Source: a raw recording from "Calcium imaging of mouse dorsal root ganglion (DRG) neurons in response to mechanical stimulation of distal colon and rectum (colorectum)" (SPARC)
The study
The authors keep the mouse colorectum connected to its dorsal root ganglia (DRG) ex vivo, in 32–34°C Krebs solution, and image whole ganglia while stimulating the gut mechanically (distension, mucosal shear) and then chemically, to characterize which afferents respond and where they lie.

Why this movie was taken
It is one of many routine recordings, not chosen for its content and possibly uneventful. It shows the L6 DRG of a female, 15.5 weeks, saline group. The stimulus, inferred from the file name, is probably graded colorectal distension (15 to 60 mmHg); onset times are not recorded. VGLUT2 sensory neurons express GCaMP6f (brighter when calcium rises); only a small share of them serve the colon. Widefield. Top: fluorescence as deposited, reduced in size. Bottom: the same field, aligned, showing each spot's rise over its baseline relative to its surroundings (black none, white 5%), lightly smoothed; it hides field-wide changes, and focus shifts, movement, debris or dust can light it up. 175 frames, one in 12 of 2100, over about 35 s (timing borrowed from this mouse's other recordings), so brief events can be missed. Scale not recorded.

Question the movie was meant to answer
Do any neurons in this ganglion change calcium during the recording, and if so which, when and for how long?

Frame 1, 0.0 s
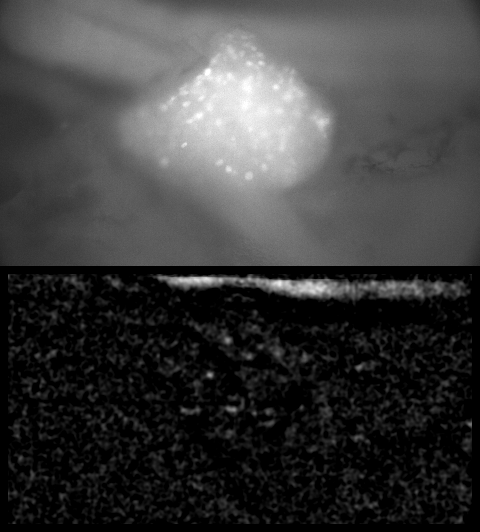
The L6 dorsal root ganglion holds the cell bodies of sensory neurons, each sending one branch to the periphery and another to the spinal cord. In mice, L6 and S1 supply much of the colorectum through the pelvic nerve. When the gut wall stretches, mechanically gated channels in the endings depolarize them and spikes travel centrally. Spikes that invade the soma open voltage-gated calcium channels, and GCaMP6f reports the calcium entry as a quick rise and a slower decay, so a responding neuron should light up alone, as a whole round soma. Distension, if that is the stimulus here, asks which of these neurons are stretch-sensitive and at what pressure; most probably serve skin, muscle or other viscera and should stay quiet.

For now the ganglion looks to be at rest. Dozens of somata stand out, many along its margins, over a glow that probably comes from deeper, out-of-focus neurons. Their steady brightness reflects reporter level, resting calcium and depth, so it does not identify active cells. A few small spots within the ganglion sit slightly above baseline, the clearest over a left-flank soma at about 3%, but one moment cannot show whether they are active. The crescents are arcs of rings several somata wide, so they are probably dust on the optics, not cells. The strong band lies outside the ganglion, so it is not neuronal firing.

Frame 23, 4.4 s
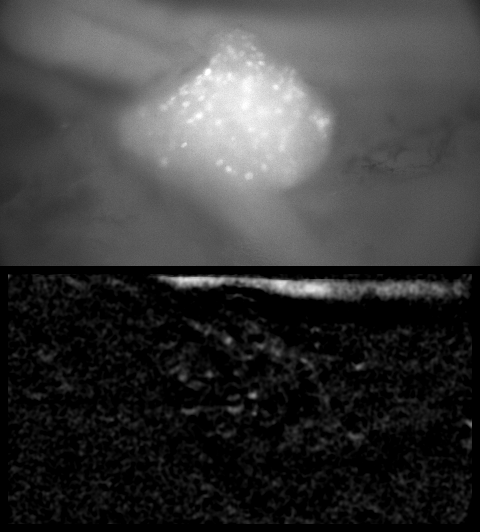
The ganglion stays near rest: over these 4.4 s no neuron shows a sudden calcium rise. A bright soma on the left flank begins about 3% above baseline, holds to about 1.2 s and sags to near 1% by 3.6 s. Calcium clearing from spikes fired before the recording could look like this, but so could slow drift, and the change is too gradual to time a burst. Two faint sites in the middle of the ganglion, about two soma widths apart, are each weakly raised in turn, one from 0.6 to 1.8 s and the other from about 3.6 s. A few spontaneous spikes in deep, blurred neurons could do this, but neither clearly exceeds its surroundings. The arcs persist unchanged, as dust would.

This quiet is what unstimulated afferents should show, since many pelvic afferents fire little until the gut wall is stretched. The ganglion itself also stays still. In other distension recordings of this ganglion it jumps abruptly a few seconds in, probably because the filling gut tugs on the attached nerve, so distension has probably not begun here.

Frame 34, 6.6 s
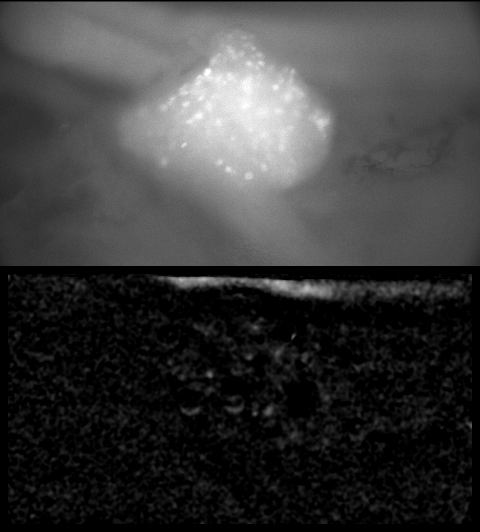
The ganglion still shows no clear calcium transient, though one site deserves watching. In its lower central part, a weak broken ring appears by about 5.6 s and looks more like a compact spot by 6.2 s, remaining faint at 6.6 s. If this is a neuron, slow filling over about a second could reflect a few spikes adding calcium faster than pumps clear it. But the rise is only about 1%, no bright soma stands out there in the raw image, and a ring is what a slight focus change makes around a cell, so I would not yet call it a response.

The spot just above it, raised at 4.4 s, has faded again, which weakens the case for sustained firing there. The thin fleck emerging at the upper margin is too narrow for a soma and is probably debris or a fibre. At 6.6 s the ganglion, motionless until now, begins to move. A filling gut could be starting to pull on its nerve, so this may be the first sign of distension, too early for any afferent's calcium to have followed.

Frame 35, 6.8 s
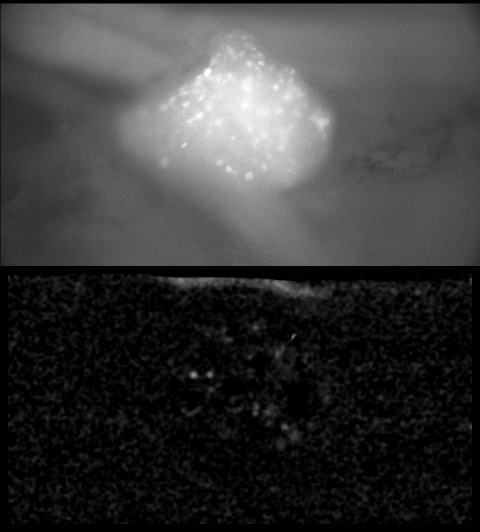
One neuron on the left flank of the ganglion has probably just become active, and the stimulus has probably just begun. A compact, filled, soma-sized spot appears there within 0.2 s, beside a bright soma, slightly raised since the start, that barely changes. GCaMP6f can rise that fast when a short burst of spikes opens calcium channels in the soma.

In the same interval the ganglion jumps toward its narrow upper end, by roughly half a soma's width. The other distension recordings of this ganglion show the same kind of jump and a shear recording of it does not, so the filling colorectum tugging on the nerve is the likeliest cause. In published work on this preparation, distension came as 5 s steps of 15, 30, 45 and 60 mmHg [PMC6513768], so this would be the lowest step.

The pull could also bring different somata into focus, and several weak patches do emerge near the lower right margin. The arcs fade because the tissue has slid away from the dust. Decay of the new signal while the tissue stays displaced would favour calcium; persistence with the new position would favour movement.

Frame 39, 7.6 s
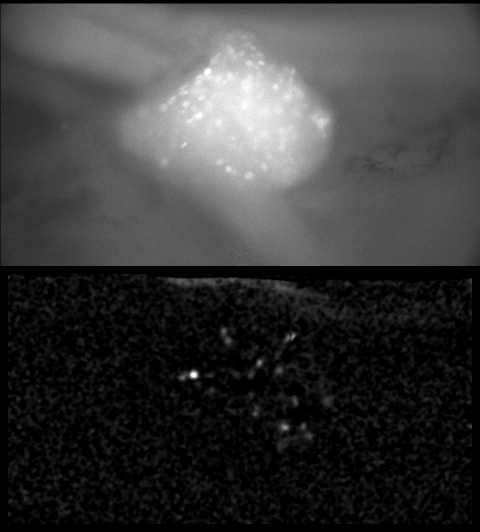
The neuron on the left flank now gives a strong calcium response. Its filled, soma-sized signal reaches about 8% above rest by 7.0 s and is still near that level at 7.6 s, so the cell is probably still firing while the gut wall is stretched. The rise starts with the pull on the ganglion, as expected of an afferent with a low stretch threshold.

Movement remains a rival, but a weaker one: the residual sideways slip could change this cell's brightness by less than 1%. A change in depth is harder to exclude. The inner neighbouring soma fades somewhat as this one grows, and weaker spots emerge across the ganglion, some as pairs or streaks, while the thin fleck at the upper margin doubles; some of that mixture is probably focus.

Two other sites climb more slowly after the pull, one in the upper centre from about 7.2 s and one to its lower right from about 7.0 s. A climb over half a second or more, after a pull that was nearly complete within 0.2 s, suits calcium building up with repeated spikes. The compact spot near the lower right margin is weaker.

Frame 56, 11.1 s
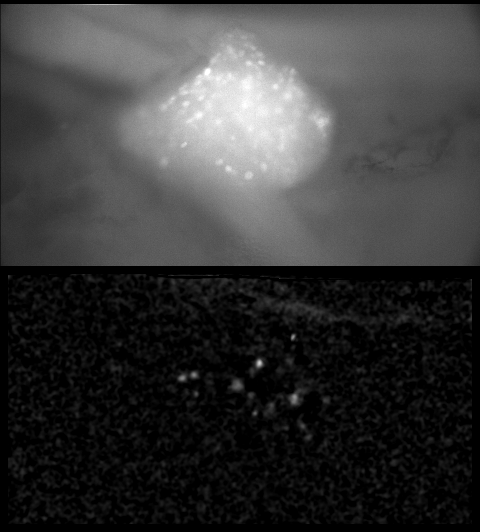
The left-flank neuron loses its calcium signal while the stretch is held. It is near 8% above rest at first, about 5 to 7% by 9.0 s and below 2% by 10.5 s, with a small rebound near 11 s. The ganglion keeps almost the same displaced position from 8.0 s, so movement does not explain the fall. Spiking that slows as the ending adapts, with pumps then clearing the soma, fits best.

An outer soma beside it brightens as it dims. This is not the inner neighbour that faded earlier, and the two centres lie about two soma widths apart, too far for slippage to swap them. Two afferents active in turn are therefore more plausible, though the outer cell already flickered before the pull and may be firing spontaneously.

The upper central neuron is the steadier one, about 6% above rest from 8 s with brief dips. The site to its lower right, which began climbing when the pull started, also stays raised. Both fit slowly adapting firing during a held stretch, as could a lasting focus change. A broader patch, perhaps a deeper neuron, emerges from 10.5 s, and the lower-right margin spot fades by 8.9 s.

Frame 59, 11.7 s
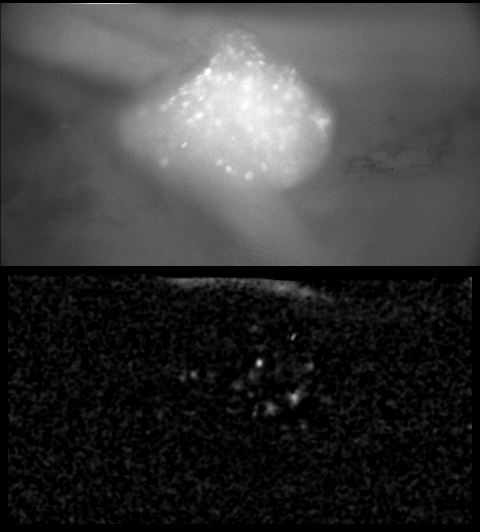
The first stretch probably ends at 11.7 s. After about 5 s in its displaced position, the ganglion slides part of the way back as the band outside it brightens, the timing expected if the colorectum empties after a 5 s step. It does not return fully, so some tension or a new resting position probably remains.

The upper central neuron keeps its raised signal through this release, and the site to its lower right weakens only slightly. That they survive the move argues against a signal created by one particular position. If the signals are calcium, firing is outlasting the stretch or has only just stopped.

Both left-flank somata dim together. In the neuron that answered first, the rebound near 11 s comes before the release and is now fading, so its response is largely over. A broad patch left of centre fades by 11.7 s while another in the lower centre strengthens slightly; these are diffuse enough for a small focus change to explain them. No clear new transient begins.

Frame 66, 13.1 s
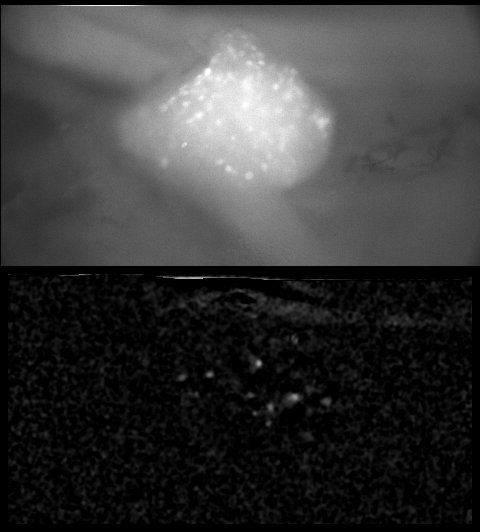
The gut probably rests for about 1.4 s and is then stretched again: the ganglion holds its partly returned position from 11.7 s and jumps back toward its narrow end at 13.1 s, further than the first time. In the published step sequence this would be the second, higher pressure.

Through the gap the upper central neuron stays about 6% above rest, so its calcium does not simply follow the ganglion's position; it weakens and gains a faint smear on one side by 12.9 s. The site to its lower right falls to about 2 to 3%. Slower firing after release could lower calcium in both, though the smear suggests a second cell or slight blur.

The left flank changes again. The first responder and the outer soma are nearly dark or dim at 12.1 s, the outer one is brighter by 12.5 s, and by 12.9 s the inner soma, which was already raised at the start, strengthens once more. These are separate cells and rise at different moments before the new pull, which looks more like independent low-rate firing than one tissue shift. The faint spot near the right margin grows from about 12.5 s, and the fleck blurs at 12.5 s. None has yet decayed clearly enough to count as a response.

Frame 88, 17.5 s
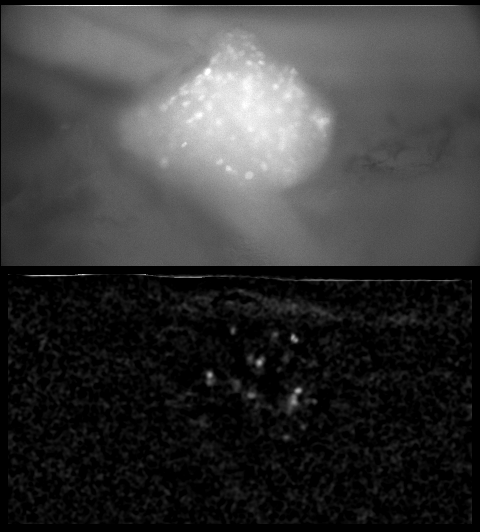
Several sites in the ganglion hold raised signals for seconds during what is probably the second distension. The ganglion stays displaced throughout, and sites that strengthen together soon after the pull are what afferents recruited by one pressure step should show. A depth change at the same moment is still possible.

The upper central neuron stays at roughly 5 to 6%, and the site to its lower right strengthens to about 5% near 14.5 s before sagging to 3%. The latter has two lobes and stretches out, so it is probably adjacent or deeper cells. Their slow decline while the position is held would fit partial adaptation. Low on the right side, a small signal rises to about 4% at 13.9 s and is mostly gone within a second, as a brief burst at the start of a step might be. A spot near the narrow upper end builds more slowly, to about 3 to 4% by 17 s.

On the left flank the inner soma climbs to about 4% by 14.5 s and fades gradually, with a second weak site appearing beside it as it dims. The pair at the upper margin lies on bright marginal somata where a slight slip changes brightness by a couple of per cent, so it is less reliable. The right-margin spot fades by 14.5 s.

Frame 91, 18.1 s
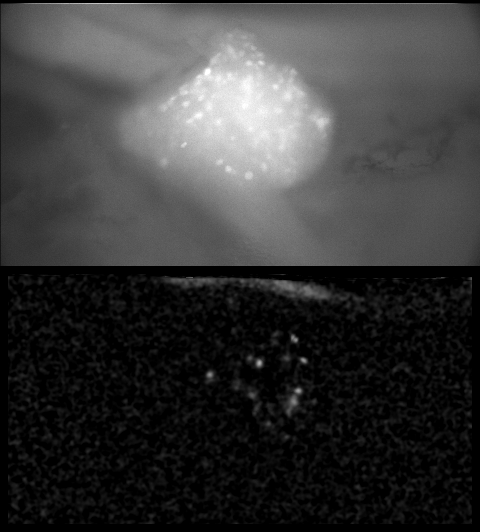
The second stretch probably ends here. At 18.1 s, after nearly 5 s displaced, the ganglion slides back toward its earlier position and the band outside it brightens, as it did at 11.7 s. The regular spacing makes a controlled stimulus likelier than stage drift.

A small signal over the somata on the upper right flank strengthens over the same interval: barely present at 17.5 s, faint and elongated at 17.7 s, compact by 17.9 s and level at 18.1 s, at about 2.5%. A short run of spikes could do this, but the spot is slightly oval and its plateau coincides with the return, so a neighbouring soma edge sliding into place could also produce it.

The upper central neuron and the two-lobed lower-right site barely change yet. Calcium takes a few tenths of a second or more to clear, so even neurons silenced at 18.1 s would still look raised. The inner left-flank spot loses its tail and looks rounder; the tail was probably a neighbouring cell. The weak lower-margin spot fades.

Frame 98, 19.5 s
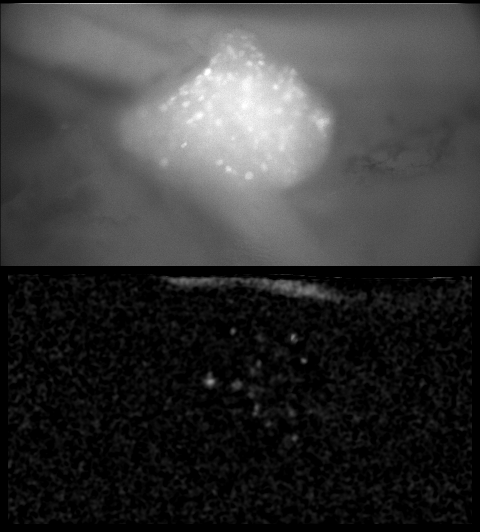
The upper central neuron and the two-lobed lower-right site lose much of their raised signals together just after the ganglion slides back. Both weaken from 18.1 to 18.5 s; by 18.9 s the lower-right site is a faint smear and the upper central signal a small remnant. Calcium would fall over this time if release of the gut wall silenced both afferents. The tissue completes its return by about 18.1 s while the signals go on falling for most of a second, which suits calcium clearance better than an offset that reverses at once. Against this, the upper central neuron hardly fell at the previous release, so the link to pressure is not consistent for that cell.

On the left flank two neighbouring somata change places in activity: the inner one fades as a second, about one and a half soma widths away, brightens to 19.5 s. That distance is too large for slippage in the aligned image, so this is not one shifting cell. A rise after the release is not what a stretch-driven afferent should show, so it may be spontaneous firing, or a change in depth. The upper right flank candidate holds to 18.5 s, then dims. No other clear transient appears.

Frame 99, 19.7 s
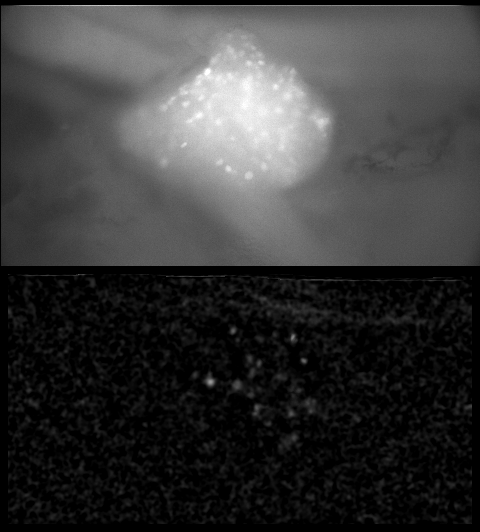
The third stretch probably begins at 19.7 s. The ganglion jumps abruptly toward its narrow end, and the band outside it collapses in the same step, about 6.6 s after the previous jump. In the published step sequence this would be 45 mmHg, a pressure classed as noxious [PMC6513768].

No neuron has yet made a clear transient in this 0.2 s. The second left-flank soma keeps its brightness while the upper tail left by its neighbour fades, and the two small spots on the upper right flank hold nearly steady. Calcium would barely fall in so short a time, and survival through the jump shows these compact signals do not depend on one exact position.

A weak, broad patch emerges toward the lower right of the ganglion as the pull arrives. It could be displacement, but the first spikes from newly recruited afferents would also look faint this early. The lower-margin spot spreads into a dim smear.

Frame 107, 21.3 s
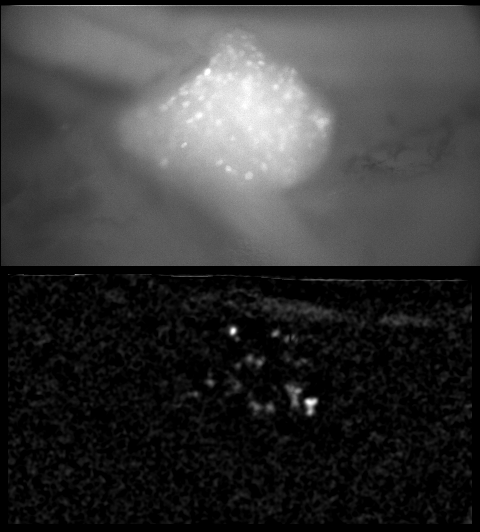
A group of neurons low on the right side of the ganglion responds to what is probably the third distension step. Their signals climb from 19.9 s, are bright by 20.3 s and reach about 5 to 7% by 21 s. The pull itself is over by 19.7 s, so a climb lasting more than a second fits repeated spiking that admits calcium faster than pumps clear it. The raw image now resolves three small round somata there, two upper and one lower, so the lobed outline is a cluster of cells rather than shifted cell edges. The ganglion was displaced just as far during the second step, when the upper two cells gave only a brief, weaker signal; a larger response at the same position suggests dependence on pressure.

A soma-like spot near the narrow upper end brightens between 20.7 and 21.1 s, to about 8%. It had risen more weakly in the previous step. Both sites also respond in the other distension recordings of this ganglion, at other focal planes, and stay flat in the shear recording, which argues against chance focus changes.

Other sites shift more ambiguously: a lower central pair sharpens, the lower-margin smear disappears and the second left-flank soma dims.

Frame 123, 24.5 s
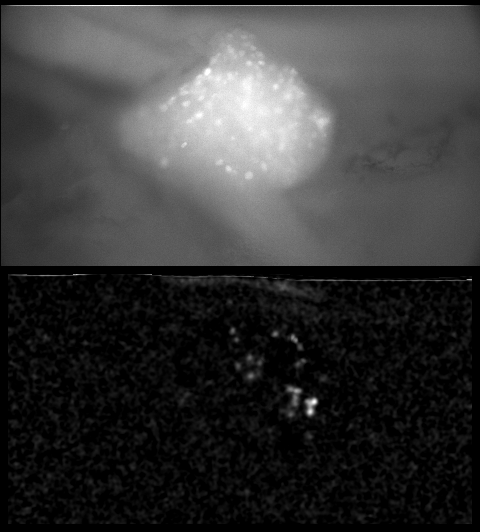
The neurons low on the right side of the ganglion hold their raised calcium for about three more seconds while the ganglion stays displaced, as slowly adapting afferents do during a held stretch. GCaMP6f would have faded within that time after one burst, so spiking is probably continuing. The three somata are not identical: the inner of the two upper cells sags toward 2 to 3% by 24 s while its partner and the lower cell stay near 6 to 7%. Different rates of adaptation at a steady position would do this, whereas a single lasting focus offset should not.

The neuron near the upper end falls quickly by 21.9 s but keeps a remnant to 23.9 s. A dynamic burst followed by weaker sustained firing fits that shape. The upper central signal strengthens at 21.9 s and then breaks into a loose ring of spots, which fits several small cells or blurred edges better than one filling soma. The lower central pair fades unevenly and is gone by 24.5 s. The ganglion has not yet slid back, so the stretch is probably still held.

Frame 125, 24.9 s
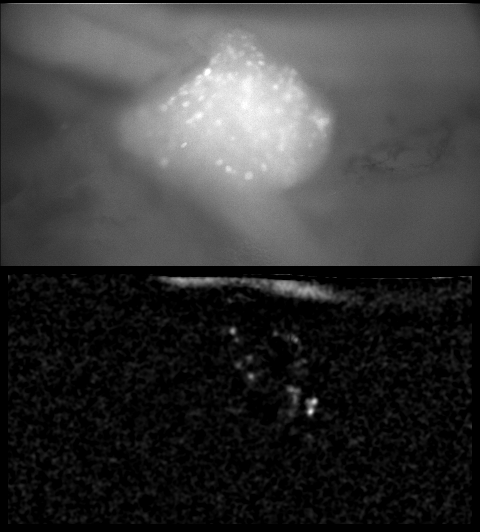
The third stretch probably ends at 24.7 s: the ganglion slides back after about 5 s displaced, and the band outside it brightens sharply in the same step. No neuron starts a clear calcium transient in these 0.4 s, and most raised signals hold or weaken.

In the group low on the right side, the inner upper soma dims first, while the outer upper soma and the lower one are still bright at 24.9 s. This is too soon after release for calcium to have cleared fully, so the next second should separate cells that stopped firing from a position effect. Their elongated neighbour dims as well.

The upper central ring loses its faintest part and the arc of spots on the upper right flank fades at the same time. Release could silence weak responders there, but no soma had clearly filled in either place, so a change of position explains them equally well. The spot near the narrow upper end strengthens slightly, too little to call renewed firing.

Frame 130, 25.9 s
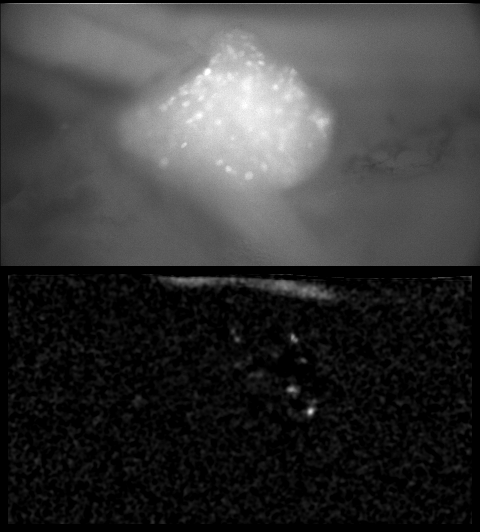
The neurons low on the right side of the ganglion part ways after the release. The outer upper soma fades from about 5% at 24.9 s to about 2% by 25.5 s, the inner upper one having gone before it, while the lower soma stays bright and compact near 7%. The tissue had already slid back by 24.7 s, so this second-long fall fits calcium clearing once two stretch-driven afferents stop spiking. The lower soma was only about 1% above rest at 18.3 to 19.5 s, when the ganglion sat in the same returned position, so its brightness now is not an effect of that position. It is probably still firing after the stretch, or clearing calcium very slowly.

The neuron near the narrow upper end fades to a remnant over the same half second, as it would if release silenced it too. Other sites are less clear: the elongated neighbour condenses into a rounder spot, a small signal on the upper right flank sharpens, and the upper central ring blurs into a faint patch. Slight focus change or weak firing could each explain these.

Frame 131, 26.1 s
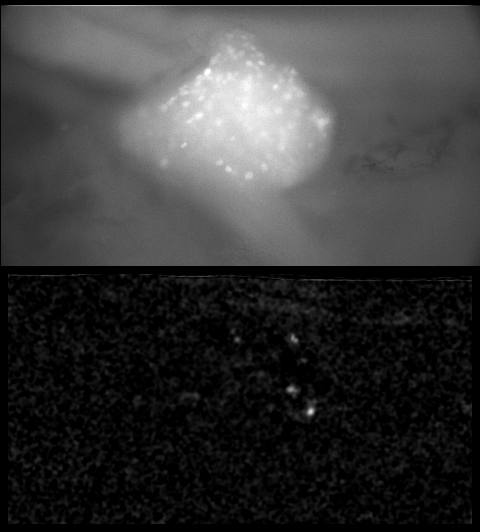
The fourth stretch probably begins at 26.1 s. The ganglion jumps toward its narrow end and the band outside it collapses, as at 19.7 s, and the interval of about 6.5 s is the same as between the earlier jumps. In the published sequence this would be the highest pressure, 60 mmHg.

No neuron starts a clear calcium transient in this 0.2 s, which is too short for a slow climb to show. The lower soma of the group low on the right side stays bright and compact through the jump, and its rounded neighbour and the small signal on the upper right flank also hold. The lower soma has now kept its signal through a return and a new pull, so it does not depend on where the ganglion sits.

The faint patch left from the upper central ring nearly vanishes. A weak arc appears left of centre, over no newly filled soma; it resembles the arcs seen at the start and is probably dust crossed by the moving tissue.

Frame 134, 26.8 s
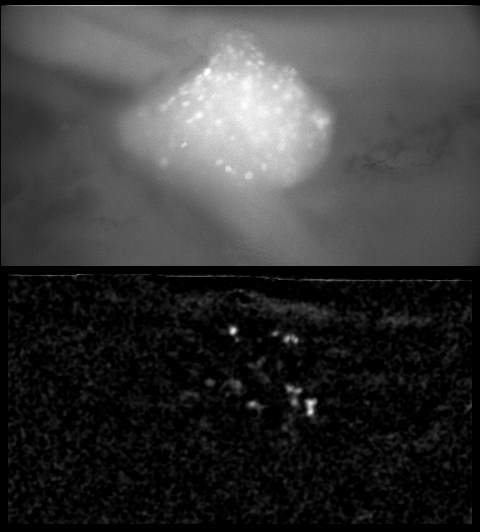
The neurons low on the right side of the ganglion respond again as the fourth stretch takes hold. The two upper somata refill from 26.4 s, reaching about 3 to 4% by 26.8 s and still climbing, with the lower soma bright throughout. The ganglion reached its new position at 26.1 s, so a climb lasting longer than the move fits renewed spiking in the same cells. Silence between stretches and refilling during the next is what stretch-sensitive afferents should show.

The neuron near the narrow upper end also fires again: one faint spot of a pair becomes compact and bright by 26.6 s, at about 6%, and holds at 26.8 s. It brightened about a second and a half into the previous stretch and within half a second of this one, as a stronger stretch might cause.

On the upper right flank the signal splits into several spots, and a lower central spot and weak patches emerge together. These may include weak responders, but they lie where a slight slip or focus change also alters brightness.

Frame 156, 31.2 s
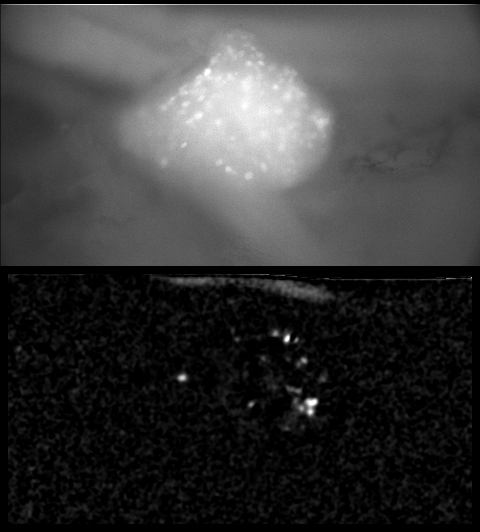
The afferents low on the right side of the ganglion stay active through the fourth stretch. Their signals strengthen by 27.6 s and remain near 6 to 8%, the upper two now as bright as the lower one and stronger than in the previous stretch. A bigger response at the same displacement fits coding of a higher pressure by slowly adapting neurons.

The neuron near the narrow upper end dims between 26.8 and 27.6 s, recovers by 29.8 s and almost vanishes by 31.2 s. Firing that waxes and wanes during one stretch could do this. On the upper right flank, one slightly oval spot builds from 28.2 to 29.8 s, to about 12%. Slip could account for only a small part, so this is probably repeated spiking, or a depth change at a bright margin.

On the left flank the outer soma, not the cell that answered the first stretch, rises from about 29 s and passes 3% before the tissue moves. It flickered before any stretch, so it need not be driven by the gut.

At 31.2 s the ganglion starts to slide back, so the fourth stretch probably ends after about 5 s.

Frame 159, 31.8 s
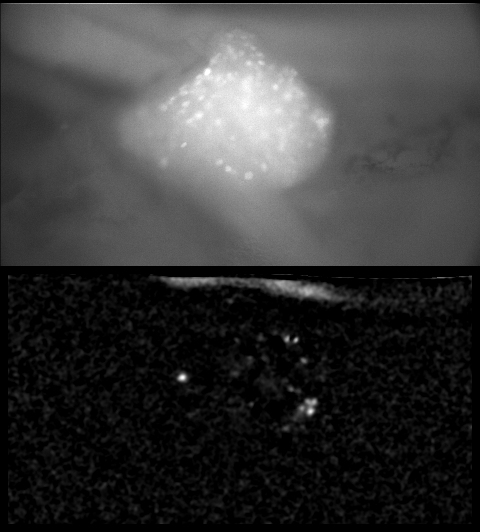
Several afferents lose calcium together just after the fourth stretch is released, and no neuron starts a clear new transient. In the group low on the right side of the ganglion, the outer upper soma falls from about 7% to under 5% and the inner one further, while the lower soma hardly changes. The ganglion has slid back by 31.4 s but the signals keep falling, which fits calcium clearance after firing stops. The same two cells faded after the previous release. The lower central spot and the short streak above the group fade too.

On the upper right flank, the oval spot dims quickly as its partner across a dark gap strengthens slightly, until the two nearly match. Release could end firing in the first; the partner lies on a bright margin where slip matters more.

The outer left-flank soma goes the other way, becoming rounder and brighter, at about 5 to 6%. Its rise began during the stretch and continues through the release, so it follows neither the tissue's position nor the pressure closely. Spontaneous firing would explain that.

